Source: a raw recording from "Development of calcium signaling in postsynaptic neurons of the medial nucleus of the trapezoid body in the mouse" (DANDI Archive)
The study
The authors image calcium in neurons of the medial nucleus of the trapezoid body (MNTB), a glycinergic auditory brainstem relay driven by the calyx of Held, in slices from mice aged one day to three weeks (hearing onset about day 12), during transmitter receptor agonists or trains of electrical stimuli.

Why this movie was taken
It is one recording of many, collected to compare receptor-driven calcium signals across ages, and was not chosen for what it shows. Slice from a female mouse, postnatal day 21; DHPG, an agonist of group I metabotropic glutamate receptors, is applied at a time and dose not stored in the file. Widefield GCaMP fluorescence brightens as calcium rises. Left: fluorescence at fixed contrast, not bleaching-corrected. Right: dF/F against the first 40 s, smoothed, background not subtracted, roughly bleaching-corrected using the last 40 s (black -7.0%, dark grey none, white +21.1%). Motion is uncorrected: paired light and dark edges suggest movement, slowly darkening cells may be bleaching, and bands or uniform shifts may be optical. 100 frames, every second raw frame, about 6 s apart, 0 to 594.9 s; pixels binned 4x4. Scale not recorded; the picture may be rotated or mirrored.

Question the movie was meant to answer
Does fluorescence in MNTB cells change during a recording with DHPG at this age, and if so when, where and how?

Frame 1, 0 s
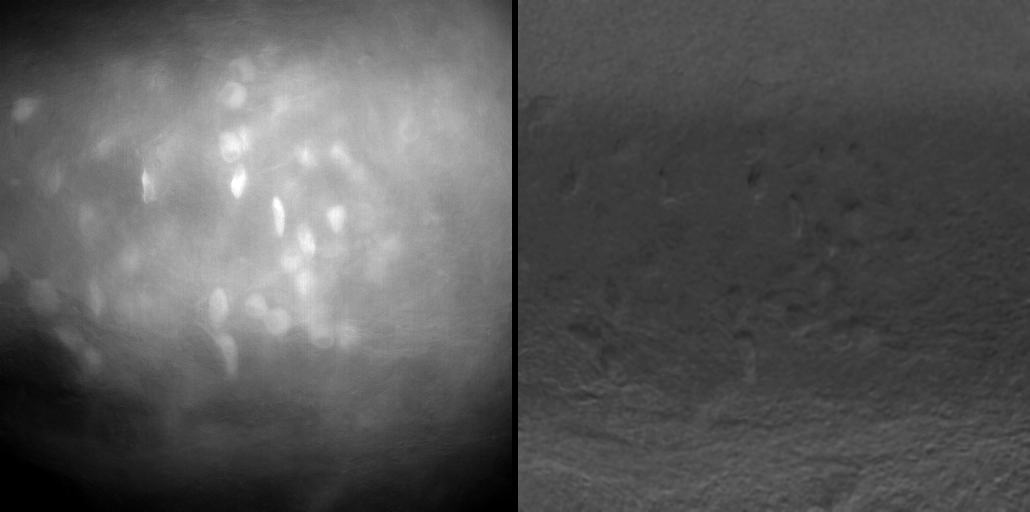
The tissue is a slice of auditory brainstem containing the MNTB, where each round principal neuron normally receives one giant glutamatergic terminal, the calyx of Held, and converts its precisely timed firing into glycinergic inhibition of other auditory nuclei. At postnatal day 21, more than a week after hearing onset, fast AMPA-receptor transmission dominates this relay. DHPG bypasses the terminal and tests group I metabotropic receptors (mGluR1 and mGluR5). In other neurons these act through Gq and phospholipase C to make IP3, which releases calcium from the endoplasmic reticulum and can also open calcium-entry pathways. Whether that coupling persists in mature MNTB cells is the question here.

The cells now appear to be at rest. GCaMP picks out a few dozen somata, mostly rounded and probably principal neurons, over a diffuse glow from neuropil and deeper cells. Several slender cells are the brightest, but raw brightness mixes indicator expression, depth and resting calcium; some could be calcium-loaded, damaged cells. In dF/F no soma stands out as a filled bright body. The thin paired light and dark edges around some cells fit slight tissue movement rather than calcium release. Since this frame lies within the baseline, it cannot show whether DHPG has arrived.

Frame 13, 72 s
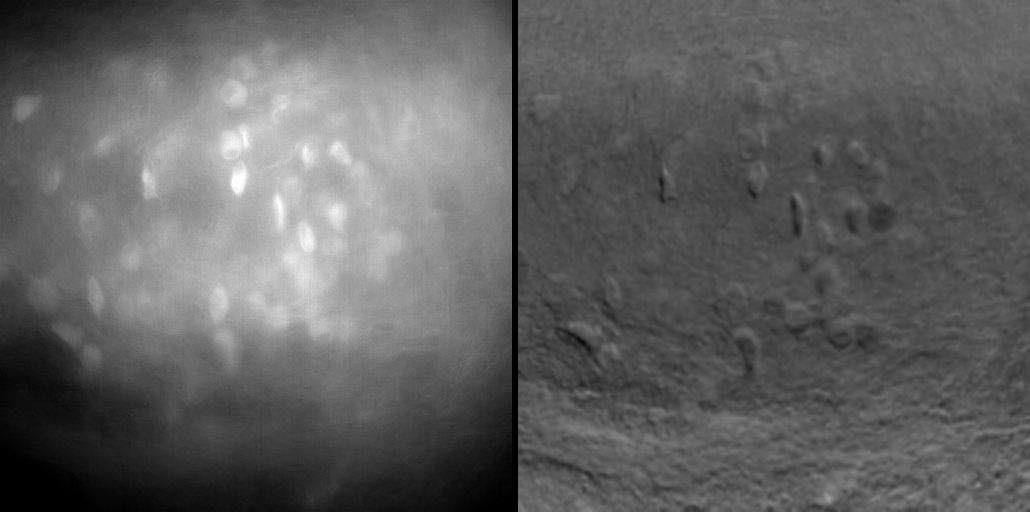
The principal neurons still give no convincing calcium rise: no soma fills in above its surroundings in dF/F. What grows instead is displacement. From about 36 s the paired light and dark edges around many somata strengthen together, and by 72 s some cells look sharper and others more blurred, so the slice is probably drifting sideways and in depth. A solution change could cause this, but drift alone does not show that DHPG has arrived.

One faintly labelled soma behaves differently. At 0 s it is a dim, rounded cell body beside a brighter one. It starts to fade at about 48 s and by 72 s has lost nearly 3% against its surroundings, so it no longer stands out in the raw image and leaves a cell-sized dark disc in dF/F. The labelled cells next to it keep their contrast, which argues against a focus change of the whole area. A fall in its resting calcium, escape of GCaMP through a damaged membrane, or a shift of that one cell in depth remain possible. Its isolation argues against a shared mGluR response, and a Gq-driven store release would be expected to brighten cells.

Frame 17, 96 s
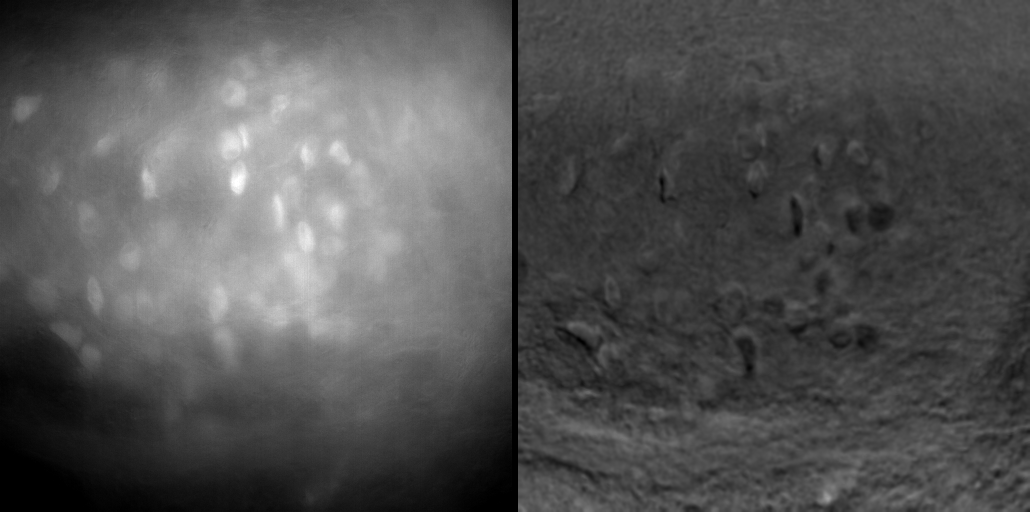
The principal neurons still show no calcium rise. The labelled somata keep their resting brightness or lose a little, and none fills in above its surroundings in dF/F, so no IP3-driven store release is visible by 96 s. That could mean DHPG has not arrived, or that these mature cells couple weakly to group I receptors; the movie cannot yet separate the two.

The faint soma that became the dark disc deepens only slightly, to about 3% below its surroundings, and then levels off. Other somata have darkened too, among them the one beside it, several nearer the nucleus border and some slender cells, but they do so slowly and with edge pairs or blurring, which fits movement and defocus. The disc's quick fall therefore still looks like an event in one cell, either lower resting calcium or lost indicator, with a local shift in depth not excluded.

The whole field brightens slightly until 84 s and then loses 3 to 4% by 96 s. Cell-poor tissue follows the same course, so this part is probably optical rather than cellular.

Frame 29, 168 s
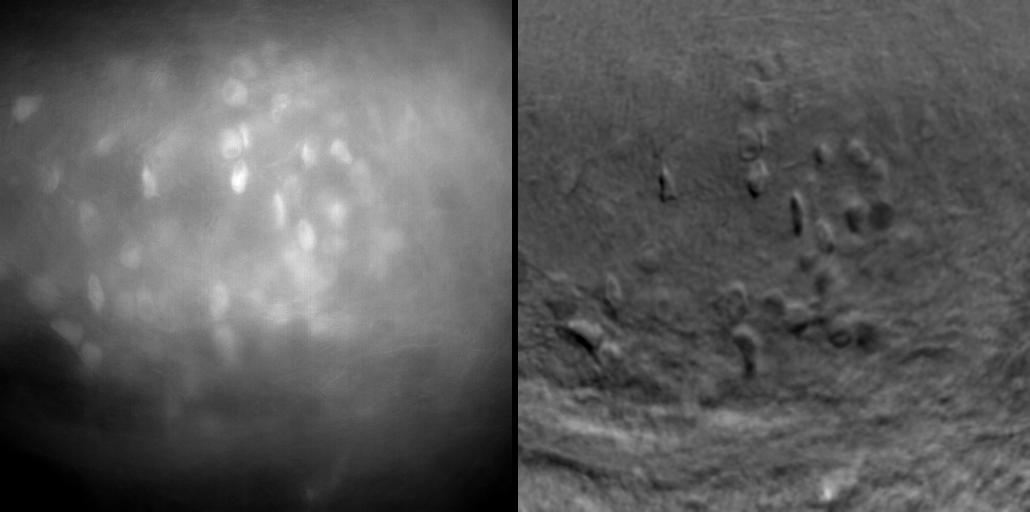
The principal neurons still show no calcium rise that I can separate from movement: through 168 s no labelled soma fills in above its surroundings. The whole field dims until about 120 s and then recovers to slightly above its 96 s level. Cell-poor tissue beyond the nucleus border follows the same course, so this is probably optical rather than a network-wide calcium response.

The dark disc stays dark relative to nearby neuropil, with little further deepening. That plateau fits a cell that has already lost its signal, whether through lower resting calcium, escape of indicator or a settled change in depth; bleaching alone should have kept darkening it. The darkened somata nearer the nucleus border keep fading slowly as they blur, which fits defocus.

The slice is still moving: edges sharpen around the upper column of somata, while those around one cell at the far side of the nucleus fade by 168 s. Without a marked application time, this silence cannot yet be read as a loss of mGluR coupling.

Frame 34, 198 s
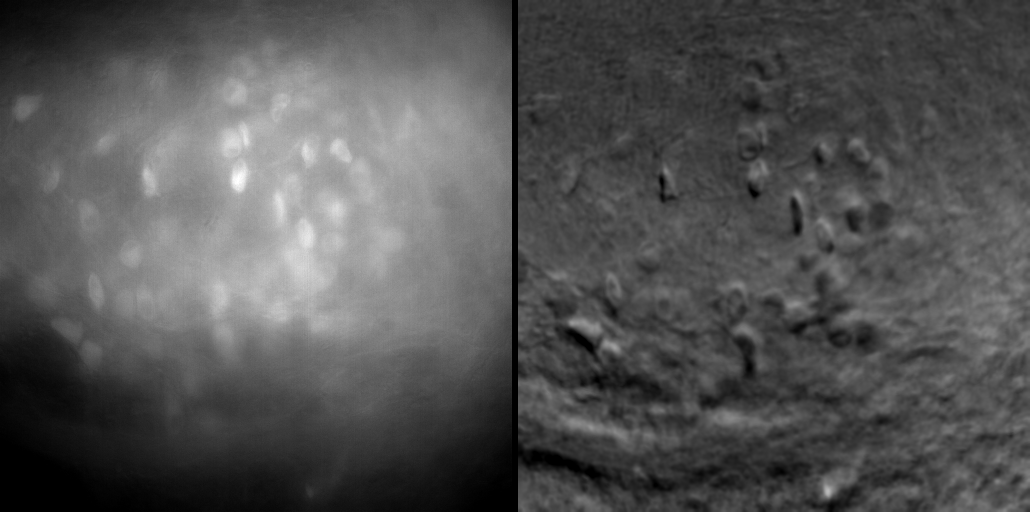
Two faint, cell-sized profiles lying side by side at the border of the labelled group now brighten briefly. One is wedge-shaped and one elongated. They switch on together between 168 and 174 s, reach about 1.5% and 0.7% above their surroundings by 180 s, and have lost half or more of that gain by 198 s. An abrupt shared onset with a slow decay, and no matching dark edge, fits a small calcium transient better than movement. Whether these are neurons or glia is not resolved. The labelled principal neurons do not join in, so this is not a shared mGluR response, and without an application time DHPG cannot be named as its cause.

A change in the opposite direction begins at about 180 s in the dense cluster near the nucleus border, where one cell-sized patch loses nearly 3% by 198 s. It is as quick and as local as the fall that made the dark disc, so a second cell has probably lost calcium or indicator, although a local change in depth is possible. The disc itself does not change.

After 180 s the upper and lower margins also dim by about 5%, while the field among the somata barely changes, which points to an optical cause. The slice keeps drifting slowly.

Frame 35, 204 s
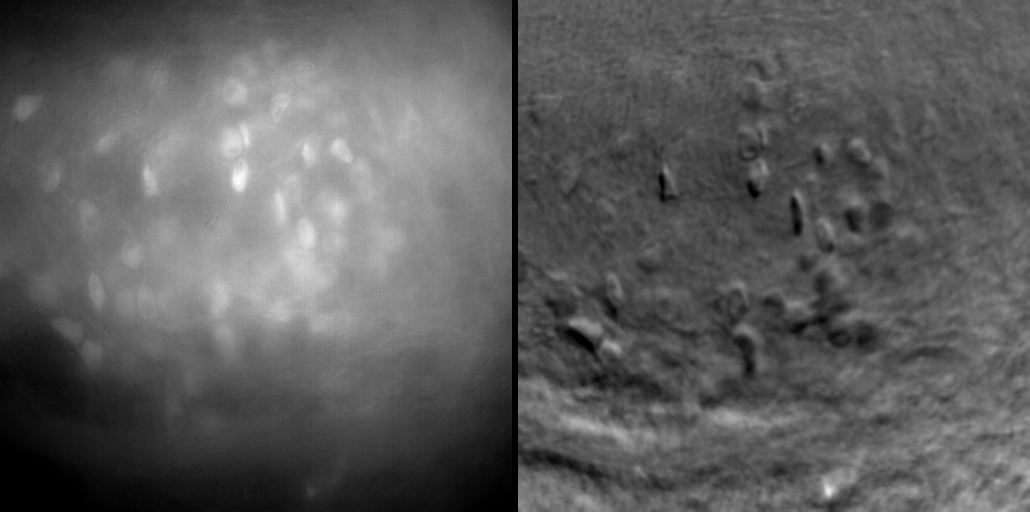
The labelled principal neurons did not visibly change their calcium over these 6 s. They keep the same edge pairs in dF/F and none fills in, so there is still no sign of store release or calcium entry driven by group I receptors. The two profiles that brightened at 174 s go on fading toward baseline, as a small calcium transient should. The newly darkened patch near the nucleus border sinks slightly further and stays local.

Tissue along both the upper and lower margins regains about 4%, while the field among the somata dims by less than 1%. This partial reversal is broad, has no cell outlines and includes cell-poor tissue, which strengthens the optical reading of the earlier dimming over a synchronized calcium fall.

The dark disc and its neighbouring soma remain dark. Their contrast is therefore local to those cells, though for the disc lower resting calcium, lost indicator and a change in depth still cannot be told apart.

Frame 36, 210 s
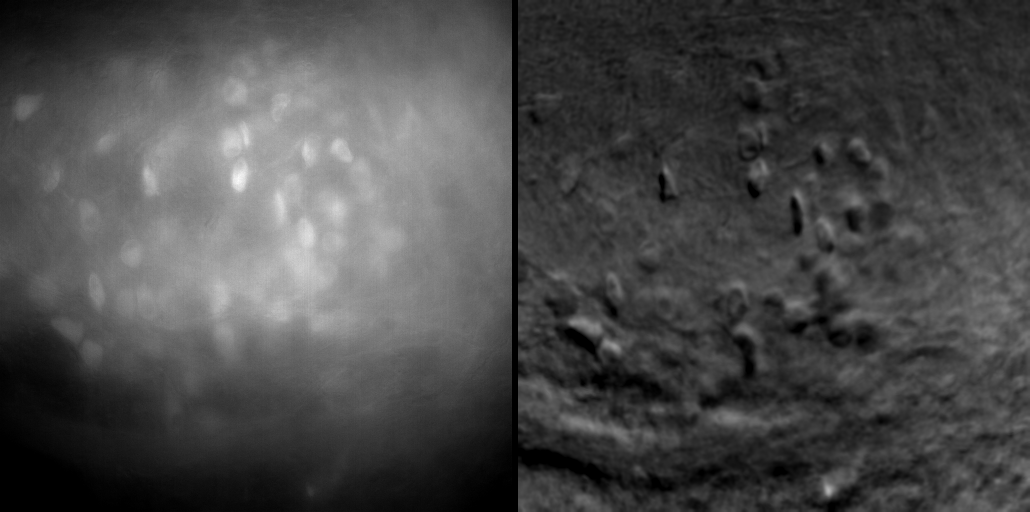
The MNTB neurons show no calcium response of their own over these 6 s. The labelled somata keep the same edge pairs in dF/F and none fills in, so no store release or calcium entry is visible, and the slice is nearly still.

What changes is the whole field, which loses a few percent of its fluorescence in one step, reversing the brightening at 204 s. Somata, neuropil and cell-poor tissue beyond the nucleus dim together, most strongly at the dim upper and lower margins. A network-wide calcium fall should follow the labelled cells, so a lamp or bath fluctuation is more likely; a small loss of stray light would weigh most, as a fraction, where tissue is dim.

The dark disc and the darkened cells near the nucleus border keep their shape and place. They look darker mainly because everything around them did, so this is not a further fall in their calcium.

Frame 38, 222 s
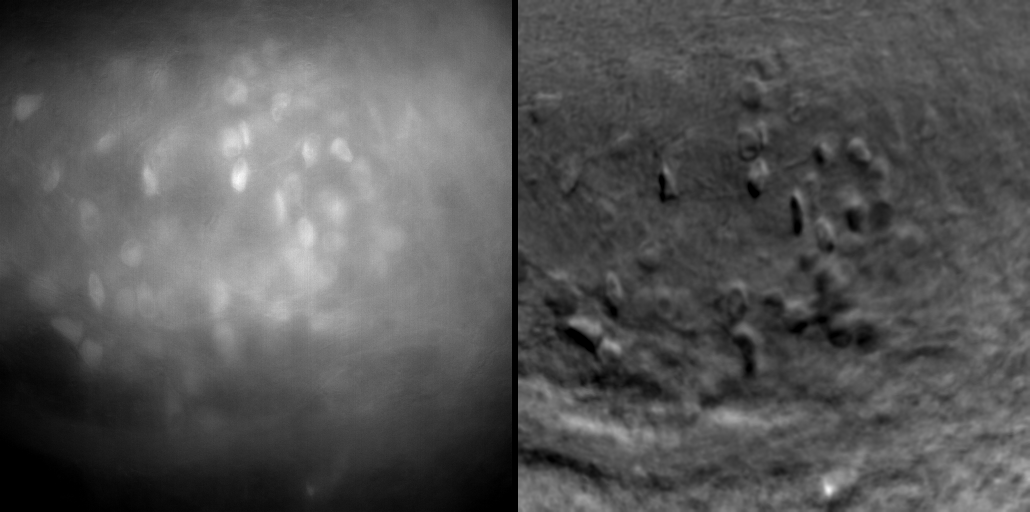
The MNTB neurons still show no calcium rise of their own through 222 s. Labelled somata keep the same edge pairs in dF/F at nearly the same strength and none fills in, so there is no visible store release or calcium entry, and the slice is almost still.

The whole field stays dim, or dims slightly more, at 216 s. By 222 s the dim upper and lower margins, outside most labelled cells, brighten in one step by about 5%, while the field among the somata hardly changes. Calcium entering principal neurons should show the opposite pattern, so fluctuating lamp or stray light remains the better explanation.

The dark disc and the darkened cells near the nucleus border keep their outlines and local contrast. Their deficit is therefore stable, which fits cells that have lost their signal or left focus, though lower resting calcium remains possible.

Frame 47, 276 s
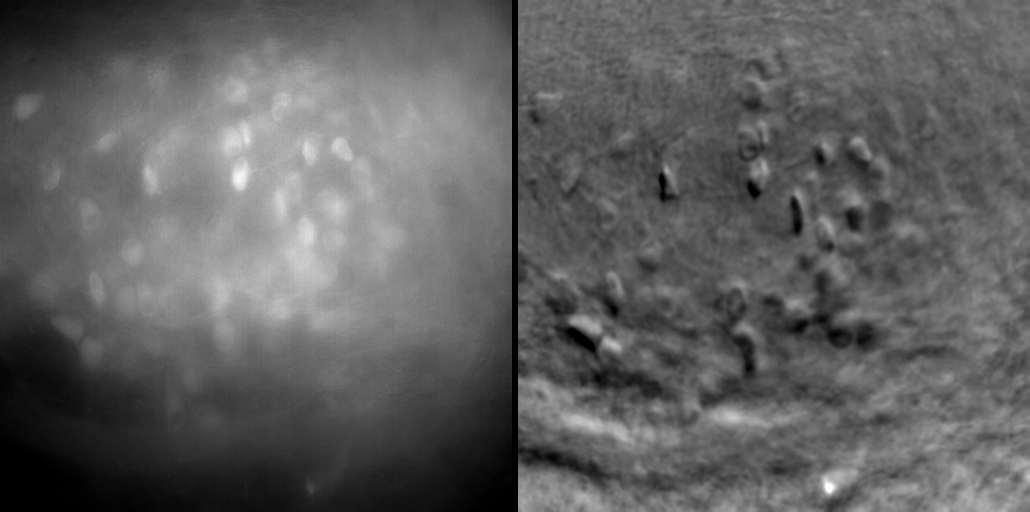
The MNTB neurons still show no calcium rise of their own through 276 s. The labelled somata keep their edge pairs in dF/F, and none fills in as store release or calcium entry would make it do. The two profiles that brightened at 174 s are back at baseline by about 240 s, and no new brief, cell-by-cell transient appears at this sampling rate, though faster ones could be missed.

The raw fluorescence is almost flat over this stretch, and the slow climb in dF/F comes largely from the bleaching correction. Somata, neuropil and cell-poor tissue share this course, so it gives no sign of a network-wide calcium change.

A few faint soma outlines become clearer among the sparser cells, on the side of the nucleus away from the dark disc. They brighten as rims or half-moons rather than whole bodies, which fits focus creeping through the slice better than a late mGluR response. The dark disc and the darkened cells near the nucleus border show no clear recovery of their own.

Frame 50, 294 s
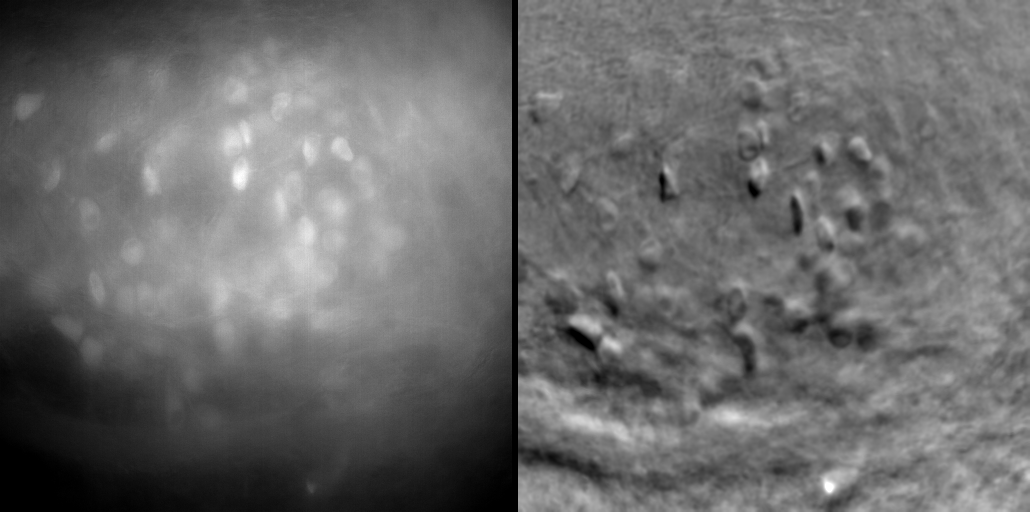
The MNTB neurons still show no clear calcium response to DHPG. At 282 s only the upper and lower margins lose about 4%, while the labelled somata stay level, and the margins recover by 288 s. At 294 s the whole field brightens by about 2% in one step. Somata and the neuropil between them gain equally, so this is probably a change in illumination rather than synchronized calcium entry. Most labelled somata keep their edge pairs, which means the slice is nearly still.

One blurred, cell-sized patch beside the dark disc is slightly brighter than nearby tissue. It has no obvious dark partner edge and overlies a soft glow in the raw image that is probably an out-of-focus soma. It was already present at 276 s and did not appear abruptly. A small sustained calcium rise in one deep cell is possible, but slowly creeping focus could equally brighten it. The disc itself does not recover.

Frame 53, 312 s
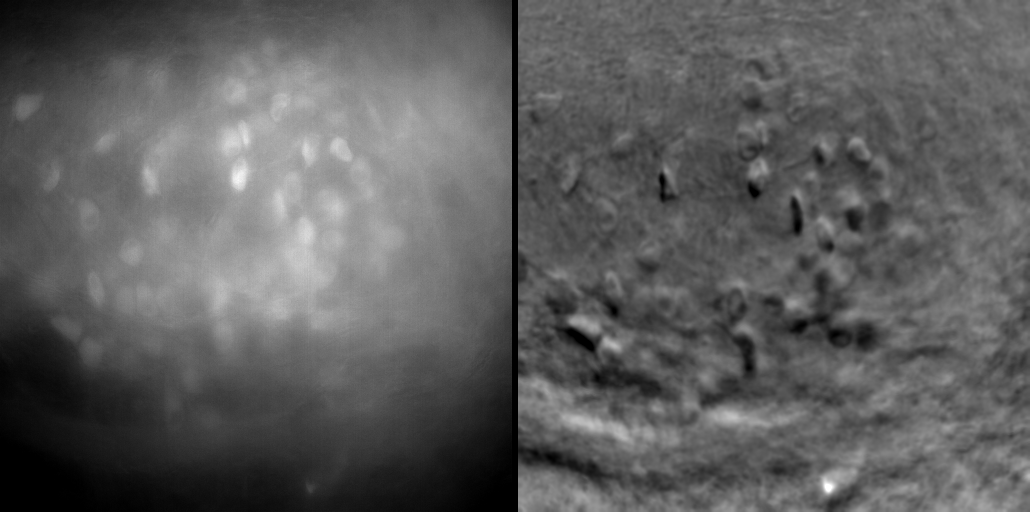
The MNTB neurons still show no calcium rise of their own through 312 s. Labelled somata keep their edge pairs in dF/F and none newly fills in, so neither store release nor calcium entry attributable to group I receptors is visible.

Fluorescence dips slightly at 300 s, returns by 306 s, then drops in one step at 312 s. Somata, neuropil and cell-poor tissue fall together, so this is probably another lamp or stray-light fluctuation rather than a synchronized calcium fall.

The blurred, brighter patch beside the dark disc dims with its surroundings and keeps its contrast, as does the disc. Both are therefore stable local differences, which suits a settled focus change better than an evolving response, though a small sustained calcium shift in either cell remains possible. A few faint somata on the far side of the nucleus lose some of their bright outline by 312 s, probably because the slice shifted slightly there.

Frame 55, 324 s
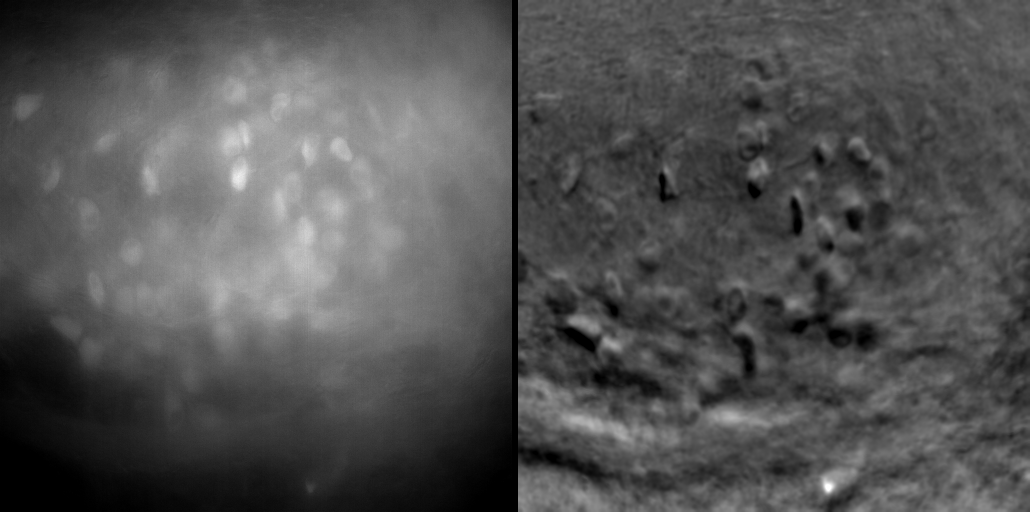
The MNTB neurons still show no calcium rise of their own through 324 s. Labelled somata keep their edge pairs in dF/F and none newly fills in, so any group I receptor activation has produced no visible store release or calcium entry.

Fluorescence continues the fall seen at 312 s, dropping again at 318 s and further by 324 s. Somata, neuropil and tissue beyond the nucleus dim together without cell outlines, so this two-step decline still looks optical rather than like coordinated calcium extrusion.

The dark disc and blurred patch dim with their surroundings and keep their contrast. One of the paired dark cells near the nucleus border has a dark rim around a paler, slightly off-centre interior. At 0 s the same soma had a bright rim around a dimmer centre, probably GCaMP-rich cytoplasm around a GCaMP-poor nucleus. That bright rim has since blurred, so its loss from focus explains the dark ring well, with lower calcium in the cytoplasm less likely. The ring was already there at 312 s and keeps its form, so it marks no new response.

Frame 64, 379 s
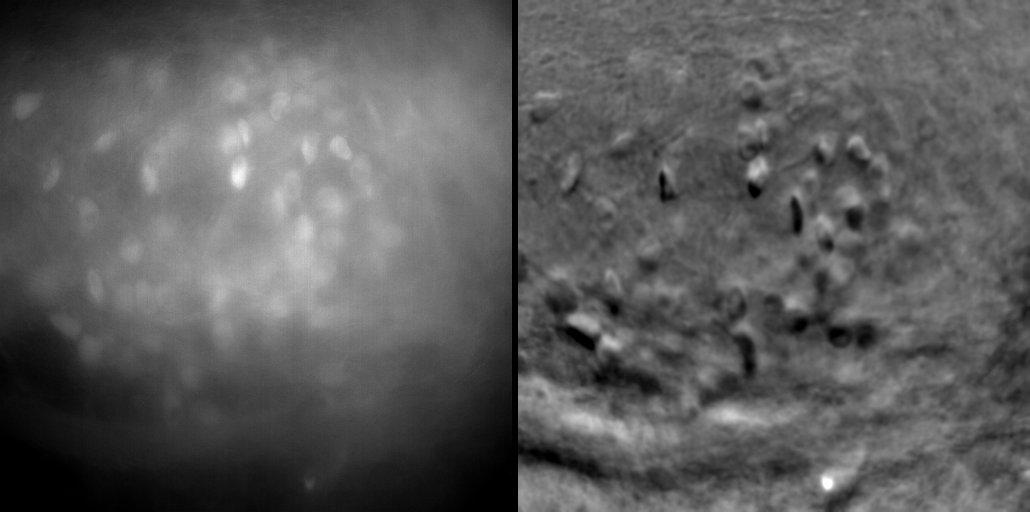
The brightest principal-like soma now gains fluorescence across its whole body. It starts to rise at about 340 s and by 379 s stands roughly 2% further above its surroundings, as a filled ellipse rather than a new edge pair. Most labelled somata nearby keep the form they had, and only one faint far-side cell brightens noticeably with it. A slow calcium rise in this one cell is possible. A small shift of this cell through focus could look the same, and a single cell is not the shared response expected of receptors bathed in agonist.

Fluorescence dips at 337 s, changes little until about 361 s, then climbs by 373 s and a little further by 379 s, somewhat more in the sparsely labelled tissue beyond the dark disc and toward the upper margin. A diffuse mGluR response in neuropil could in principle brighten tissue between somata. However, this rise follows no cells or processes, reaches cell-poor tissue and comes after similar reversals, so uneven illumination or stray light is more likely.

The dark disc, the blurred patch beside it and the dark cells near the nucleus border keep roughly the same contrast. This is neither recovery nor a new response, and their cause remains unresolved.

